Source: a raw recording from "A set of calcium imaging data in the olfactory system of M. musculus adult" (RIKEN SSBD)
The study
In vivo two-photon GCaMP imaging at several levels of the adult mouse olfactory system, comparing activity during nasal airflow (natural breathing, artificial sniffing or continuous flow) and during odors at several dilutions.

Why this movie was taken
It is one recording of a series with octylamine 1:100 under periodic or continuous airflow. This one is labelled periodic, inferred as one artificial sniff per 0.6 s. The target is olfactory bulb mitral/tufted cells, probably their dendrites in glomeruli (inferred). GCaMP (variant not recorded) brightens when calcium rises. Both panels show the same 509 x 24 µm strip, 0.66 µm per pixel. Top: fluorescence in gray. Bottom: dF/F against the mean of 47-52 s (black no change, red +30%, yellow +80%, white +150% or more, blue -25%, cyan -50%), blurred by 4 µm. There are 207 frames, 0.106 s apart, each the mean of 3 scans, from 47.0 to 68.8 s of a 76 s recording. Odor onset is not recorded; about 54 s is inferred from other trials, and the offset is unknown. Airflow and breathing traces are absent. Motion and bleaching are not corrected.

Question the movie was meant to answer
Does fluorescence along the strip change around the odor period or with the airflow rhythm, and if so where, when and in which direction?

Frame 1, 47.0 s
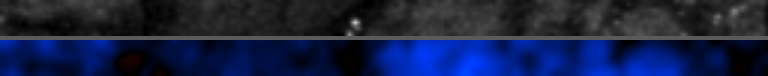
The strip probably crosses several olfactory bulb glomeruli, where mitral and tufted cells spread their apical dendritic tufts. Sensory axons expressing one odorant receptor type converge on each glomerulus and release glutamate onto these tufts, while periglomerular and short-axon cells restrain both partners. Depolarization lets calcium into the dendrites, and GCaMP brightens. In other work, airflow alone can drive this circuit because many olfactory sensory neurons are mechanosensitive, so each artificial sniff may deliver a pulse of input even without odor. The experiment asks how octylamine, an amine odor, changes activity on top of that rhythm: it could excite some glomeruli, suppress others or disturb their timing.

This frame precedes the inferred odor onset. Broad, dim patches of neuropil, separated by darker gaps that may be vessels or glomerular borders, carry resting GCaMP signal; the few bright puncta cannot be assigned to a cell type. Calcium is below its 47–52 s average along much of the strip, most strongly in the patches right of the central puncta, at roughly 25% down, and only weakly in the stretch left of them. Because that average includes ongoing activity, these dendrites are probably in a trough between sniff-driven rises, though one frame cannot exclude tissue movement.

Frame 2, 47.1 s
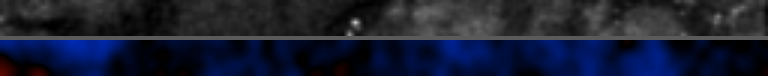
The patches right of the central puncta recover most of their calcium deficit within about 0.1 s, moving from roughly 25% below their average to about 10% below or nearly level, and their neuropil brightens in the raw signal too. A rise this fast is within reach of GCaMP when many dendrites in a tuft depolarize together, so these glomeruli may be leaving a trough as a sniff-driven volley of sensory input arrives. No odor is expected yet, so airflow or spontaneous activity would have to supply the drive.

The strip does not act as one unit: the far left end stays below average and dips slightly further, beside a small edge spot that rises above it. Glomeruli could differ in phase, but neighbouring changes of opposite sign also fit tissue movement. The puncta hold their place, which argues against a large sideways shift but not a focus change. Only a repeat near 0.6 s would tie this rise to the sniff.

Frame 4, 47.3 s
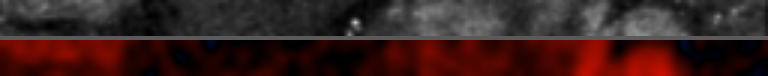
The dendritic tufts are now filling with calcium, as expected if a volley of sensory input has reached several glomeruli. Most of the rise right of the central puncta comes in the first 0.1 s, taking those patches from below average to above it. Growth then slows in most of them, while the rounded patch farther right, probably one glomerulus, climbs on to about 20–25% above average. The far left patch rises too, reaching roughly 15% above, but it completes its rise about one frame later. Its earlier lag therefore looks more like a delay than opposition, perhaps from later sensory input or stronger local inhibition.

The dim stretch left of the puncta changes much less and the far right end hardly at all, so the rise is not uniform along the strip. The puncta and the left-hand texture stay within about 0.2 µm of their place, so sideways movement cannot produce it, although a focus change is not excluded. Airflow remains the likely drive before odor, though a rhythm is still unproven.

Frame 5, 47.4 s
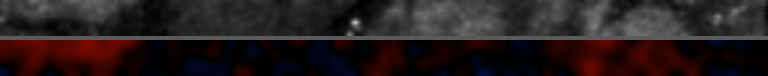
The dendritic tufts right of the central puncta are already losing calcium, probably because the sensory volley has ended and local inhibition is curbing further firing while pumps and buffers clear the calcium. The rounded patch falls from about 20–25% above average to under 10%, dimming in the raw signal as well, and the broader neuropil nearer the puncta returns close to its average. The far left patch instead holds at about 10–15% above, so it rose later and is now outlasting the others, which supports a difference in timing between glomeruli.

The rise took about 0.2–0.3 s and the fall has only begun, so the event could fit one 0.6 s sniff, but no cycle has yet repeated. Measured from the trough at 47.0 s rather than from the average, the right-hand patches have lost only about a third of their rise in 0.1 s. That is within reach of fast GCaMP variants, so focus movement is not needed to explain it. The left patch's persistence and the steady puncta also argue against uniform movement, though tilt of the tissue could still spare part of the strip.

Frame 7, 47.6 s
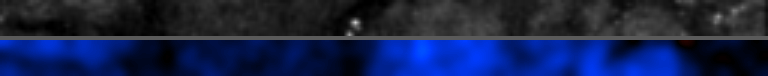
Dendritic calcium has fallen back to a trough, probably because sensory input has paused between sniffs and clearance now exceeds entry. The tufts right of the central puncta drop first, to roughly 15% below average by 47.5 s and 20–25% by 47.6 s, and the rounded patch also reaches about 20% below. The far left patch starts from its late high and loses its excess within 0.1 s, reaching about 15% below at the end, so its delay has nearly closed. This need not mean active suppression, since the average includes the peaks.

The full cycle takes about 0.6 s. The 47.0 s pattern returns, deep to the right and weak in the dim stretch left of the puncta, which fits the sniff period, though one cycle is not a proven rhythm. The puncta hold their place and brightness and the far right end barely changes, which argues against uniform dimming or focus movement as the main cause of the fall.

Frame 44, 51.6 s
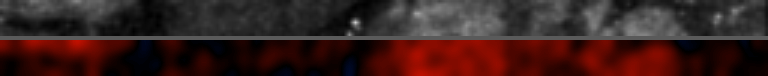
The dendritic tufts are still swinging with the airflow, and no lasting change in the tissue is evident. Calcium falls over about 0.3 s to the same trough, roughly 20–25% below average, seen at 47.6 s, then climbs to about 20% above or slightly more within 0.2 s. The matching troughs lie 3.6 s apart, which fits six 0.6 s sniffs. In a companion recording of the same site under continuous airflow this rhythm is absent, so pulsed airflow is very probably its drive. The puncta scarcely change brightness with the cycle, so focus movement contributes little.

The glomeruli keep an order, though most differences are shorter than one frame. In this cycle the broad neuropil just right of the puncta crosses its average first and is already easing from its peak, while the rounded patch and far left patch still hold their high. Over the cycles since 47.0 s the far left patch trails by about 40 ms and the rounded patch by only about 15 ms. Sensory input probably reaches them at different times, or local inhibition holds them back differently. A faster rise than fall suits calcium entry followed by slower clearance. This rhythm is the baseline against which octylamine must be judged.

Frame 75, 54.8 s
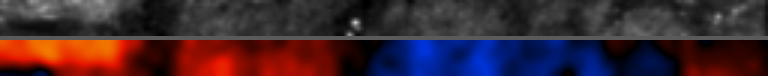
Octylamine has probably now reached its receptors, because several regions fill with calcium out of step with the airflow rhythm. The cycle just before looks ordinary, with troughs at 54.2 and 54.7–54.8 s around a peak at 54.4–54.5 s. Then, within 0.1 s, the far left patch jumps from about 10% below average to roughly 45% above. The dim stretch left of the puncta, which follows the airflow only about a third as strongly as the right-hand neuropil, rises 20–30%, and the far right end rises more weakly.

The far left tuft used to lag but now leads, before the usual upswing. Strong receptor activation probably makes the sensory axons fire earlier and together; in other work, glomeruli with larger responses tend to start earlier (PMC12236928).

The broad neuropil right of the puncta stays about 15–20% below average, its normal trough depth, so this is not yet evidence of odor suppression. Such selectivity, with the puncta in place and brightening in the raw signal, makes focus movement an unlikely main cause.

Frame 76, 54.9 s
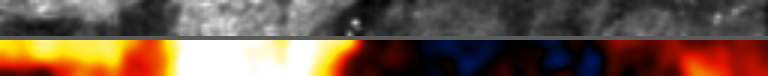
Octylamine is now strongly driving the glomeruli in the stretch left of the puncta. Dendritic calcium there leaps from 20–30% above average to 150% or more within 0.1 s, overtaking the far left patch, which reaches about 80–90%. The far left tuft had led it, so the earliest glomerulus here is not the most strongly driven one. The stretch is about 100 µm wide at half its height and a thin dark seam divides it into parts of roughly 70 and 30 µm. Mouse glomeruli have a median diameter near 78 µm (PMC12686850), so this is probably one glomerulus and the edge of another. Many mitral/tufted dendrites probably depolarize together because their sensory axons carry a receptor sensitive to this amine. This tissue followed airflow only weakly, so odor sensitivity and airflow drive need not go together.

The far right end rises too, locally to about 50%. The broad neuropil right of the puncta only recovers from about 15–20% below average to near average, much like its ordinary upswing at 47.1 s, so it shows neither clear odor excitation nor suppression. The dark gap between the two left regions rises less, perhaps through out-of-focus light.

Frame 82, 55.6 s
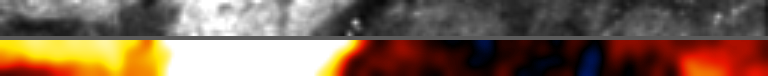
Octylamine now drives its responsive glomeruli in bursts with the 0.6 s spacing of the sniff. The stretch left of the puncta climbs further until 55.1–55.2 s, eases at 55.4–55.5 s, with parts slipping just below 150%, and refills by 55.6 s. dF/F is capped there, but the raw signal puts its peaks near 250% above average. The far left patch falls from about 90% above average to roughly 30%, then jumps back within about 0.2 s, and the far right end follows more weakly. In the companion recording under continuous airflow, odor bursts keep this spacing, so the odor itself is probably pulsed and each pulse renews receptor activation. Calcium never returns to baseline between bursts, through continued firing or incomplete clearance.

The tufts right of the puncta keep a smaller rhythm, and the broad neuropil swings about a quarter less than before odor. The rounded patch keeps its old beat, dipping to about 15–20% below average at 55.4 s, whereas the broad neuropil now reaches its trough about a frame later and shallower. Under continuous airflow each odor burst is followed by a small dip in this neuropil, which supports lateral inhibition from the driven glomeruli, although one cycle here cannot establish it.

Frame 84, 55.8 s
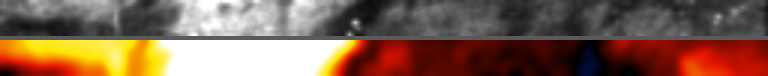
The driven glomeruli are holding near the top of their burst, and the airflow-coupled tufts are just reaching their smaller peak. The far left tuft stays near 90% above average through 55.7 s and by 55.8 s has begun to lose calcium, most at its outer edge, while the stretch left of the puncta remains beyond the dF/F cap. Sustained receptor input probably balances clearance for these few tenths of a second.

The broad neuropil right of the puncta turns from patchy, near-average calcium to mostly 10–15% above by 55.7 s, about one frame after the odor-driven burst, then plateaus. The rounded patch reaches about 15% and starts to ease while the broad neuropil still holds, reversing their usual order because the broad neuropil is late. A second shallow cycle strengthens the case that this neuropil's airflow response is blunted, perhaps by lateral inhibition, though weaker airflow drive or sensory adaptation could do the same. The rounded patch is much less affected. A narrow dark gap beside it stays near or slightly below average, and cannot be read as a suppressed glomerulus.

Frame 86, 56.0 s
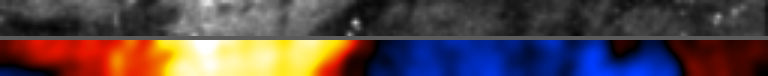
Calcium is draining from all the sampled glomeruli as this pulse of input fades, but the odor-driven ones keep a large excess. The far left patch falls from about 80% above average to roughly 25%, just under its last between-burst low. The stretch left of the puncta dims in the raw signal from 55.9 s, and by 56.0 s most of it has dropped below the dF/F cap, to roughly 90–150%. This low is deeper than the one at 55.4–55.5 s, so octylamine drive may be waning through receptor adaptation, inhibition or falling odor concentration; one cycle cannot say which.

The broad neuropil right of the puncta passes its average at 55.9 s and sinks to about 15% below, no deeper than its pre-odor troughs, which speaks against sustained suppression so far. Part of the rounded patch falls slightly ahead of it, reaching about 25% below, while its other edge stays near average. The rounded patch again holds its pre-odor beat and the broad neuropil trails, so the odor seems to delay the glomeruli nearest the strong responder more than those farther away.

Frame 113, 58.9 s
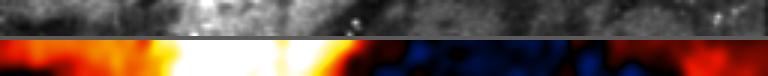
Octylamine is still driving its glomeruli about four seconds after the first response, now with deeper pauses between bursts. The stretch left of the puncta refills beyond the dF/F cap at 58.6–58.7 s, but falls to roughly 70–130% above average at 58.4 s, whereas its low at 55.4–55.5 s barely left the cap. The far left tuft swings from about 10–30% to 60–80%, a lower peak than before. Partial receptor adaptation or stronger local inhibition could let calcium clear further between odor pulses while each one still evokes a strong burst; weaker odor delivery is also possible.

The odor-driven tufts still lead, well up by 58.5 s while parts of the broad neuropil to the right remain below average. That neuropil peaks near 10%, with troughs close to 20% below, so its airflow response stays blunted without sustained suppression. It no longer runs late: the rounded patch again trails it slightly, being the last to fall at 58.9 s, so the odor's effect on its timing was confined to the first bursts.

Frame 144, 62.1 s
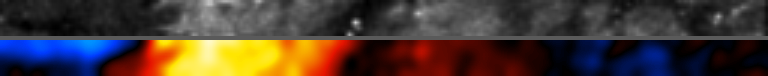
Octylamine delivery has probably ended, and its withdrawal releases a burst in the glomeruli it did not excite. The last odor burst peaks at 60.5–60.6 s; the one due at 61.1 s is missing. On exactly that beat the whole neuropil right of the puncta jumps to about 50% above average, several times its recent peaks, then reaches about 35% at 61.6–61.7 s. The rounded patch rises to about 55% and then only 17%. Sudden release from lateral inhibition would explain such a rebound; other work on mitral/tufted dendrites also suggests release from odor-evoked inhibition at odor offset (PMC13066794). Under continuous airflow the companion recording shows less than 10% there, so the rebound seems to need an airflow pulse to reveal it.

The far left tuft instead sinks below average from 61.0 s, to roughly 25–40% below by 62.1 s, deeper than its pre-odor troughs, and hardly follows the airflow. It sinks similarly under continuous flow, so the undershoot does not depend on sniffs; adapted sensory neurons, inhibited axon terminals or hyperpolarized dendrites could cause it. The far right end has lost its odor response.

The stretch left of the puncta drops to about 40% excess at 61.3 s, then climbs to about 85% by 62.1 s while the neuropil to the right is falling. Lingering odor or slow release from inhibition could drive it.

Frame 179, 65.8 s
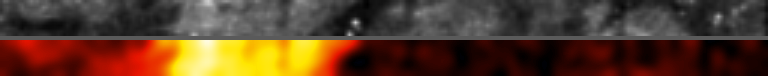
The strongest responder, the stretch left of the puncta, remains highly active without the odor-driven bursts, while the rebound to its right fades. Its calcium cycles between about 85% and 130–150% above average, higher than around 62.1 s, peaking when the neighbouring tufts reach their trough and dipping when they peak. In the companion recording under continuous airflow, the same stretch climbs to a steady level near 150% with no bursts. Its firing therefore does not need sniffs; airflow pulses more likely cut dips into sustained activity. Lateral inhibition from the airflow-driven neighbours could do this, or each pulse could briefly thin the odor at the receptors. What sustains the firing is unknown: octylamine lingering in the mucus or tubing could, since trace-amine receptors detect some amines at very low concentrations (PMC6056506), and so could prolonged firing within the bulb.

The far left tuft recovers from its undershoot over about three seconds and again follows the airflow, from about 10% below average to 25% above. The broad right neuropil's peaks shrink sniff by sniff, from about 23% at 62.3 s to roughly 5%, with troughs near 20% below, so its strong swings were a transient rebound. The far right end stays near its average.

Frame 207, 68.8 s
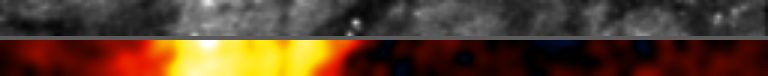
The strongest responder left of the puncta is still cycling at the end of the movie, half a sniff out of step with its neighbours. Its calcium climbs from about 90% above average to 150% or more at 68.5–68.6 s, then drains by 68.8 s as the neighbours rise, five sniffs after the peak at 65.6–65.7 s. The neighbours' troughs still fall where the 0.6 s rhythm from before odor predicts, so the opposite timing belongs to this stretch. The fixed offset fits dips imposed by each airflow pulse; under continuous flow the same stretch stays high and steady to the end.

Its lows have risen since 62.1 s, which simple odor washout would not predict; receptors or dendrites could be recovering from adaptation or inhibition while some octylamine remains.

The far left tuft again lags the right-hand neuropil, peaking near 30% at 68.3–68.4 s. Its original airflow order has returned, but the lag is now about 80 ms, twice that before odor. The right-hand neuropil now barely exceeds average yet falls about 20% below, so its whole cycle has sunk and its swing is about 30% smaller than before odor. Lingering inhibition could do this. Uniform bleaching is a poor explanation for the whole change, because the puncta stay within several percent of their early brightness and the far right end has risen slightly above average.

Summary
Sensory axons carrying one receptor type converge on each glomerulus and excite mitral/tufted dendrites, while local interneurons restrain both; GCaMP reports the resulting dendritic calcium. Before odor, several glomeruli cycled every 0.60 s, from roughly 20–25% below average to 20% above, the far left tuft trailing the broad right-hand neuropil by about 40 ms. At 54.8 s octylamine probably reached its receptors: the far left tuft rose first, then the stretch left of the puncta and, more weakly, the far right end. The stretch passed 150% by 54.9 s and peaked near 250%. These regions then burst every 0.6 s, with deeper pauses by 58.9 s, while the right-hand neuropil's airflow swing shrank by about a quarter. The last odor burst peaked at 60.5–60.6 s. At 61.1 s, when the next was due, the right-hand tufts instead jumped about 50%, a rebound that faded over several sniffs. The far left tuft undershot until about 63 s and then resumed following airflow. The stretch fell to about 40%, climbed again, and stayed high to the end, dipping whenever its neighbours peaked.

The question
Calcium changes with both the odor and a 0.6 s rhythm, so the movie answers the question clearly for where and in which direction, and partly for timing and cause. The pre-odor rhythm, strongest right of the puncta, is absent at the same site under continuous airflow, so pulsed airflow very probably drives it. Frames at 54.8–54.9 s show odor-related rises in the far left tuft, the stretch and the far right end; their bursts persist under continuous airflow, so the odor was probably pulsed. The right-hand neuropil shows smaller swings during odor without sustained suppression, and a rebound at 61.1 s. The far left tuft falls below average around 62.1 s. A second periodic-airflow recording repeats all of these changes. Missing airflow and odor traces and the 150% cap limit the answer; sideways movement is below about 0.5 µm, and uniform bleaching is small.

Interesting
1. After probable offset, the strongest responder cycled half a sniff out of step with its neighbours. Under continuous airflow it stays steadily high instead, so airflow pulses probably cut dips into sustained activity. Whether they act by lateral inhibition or by thinning residual octylamine is unknown. Recording axon and dendrite calcium together, with odor concentration at the nose, while varying sniff rate would help.

2. The stretch that followed airflow only about a third as strongly as the right-hand neuropil gave the largest odor response. Its receptor neurons may be weakly mechanosensitive but very sensitive to amines, or its resting input may be strongly inhibited. The contrast is clear, although its dim baseline and the unsubtracted detector offset may understate its airflow response. Airflow-pressure and octylamine dilution series, with receptor identification, would test this.

3. Right-hand airflow responses shrank during odor and rebounded sharply on the first sniff without it, while the far left tuft undershot. Under continuous airflow each odor burst is followed by a small dip in the right-hand neuropil, which favours lateral inhibition and its release; adaptation or feedback inhibition could explain the undershoot. The changes are well supported, the mechanisms less so. Blank-air trials and local GABA-receptor block would separate these.

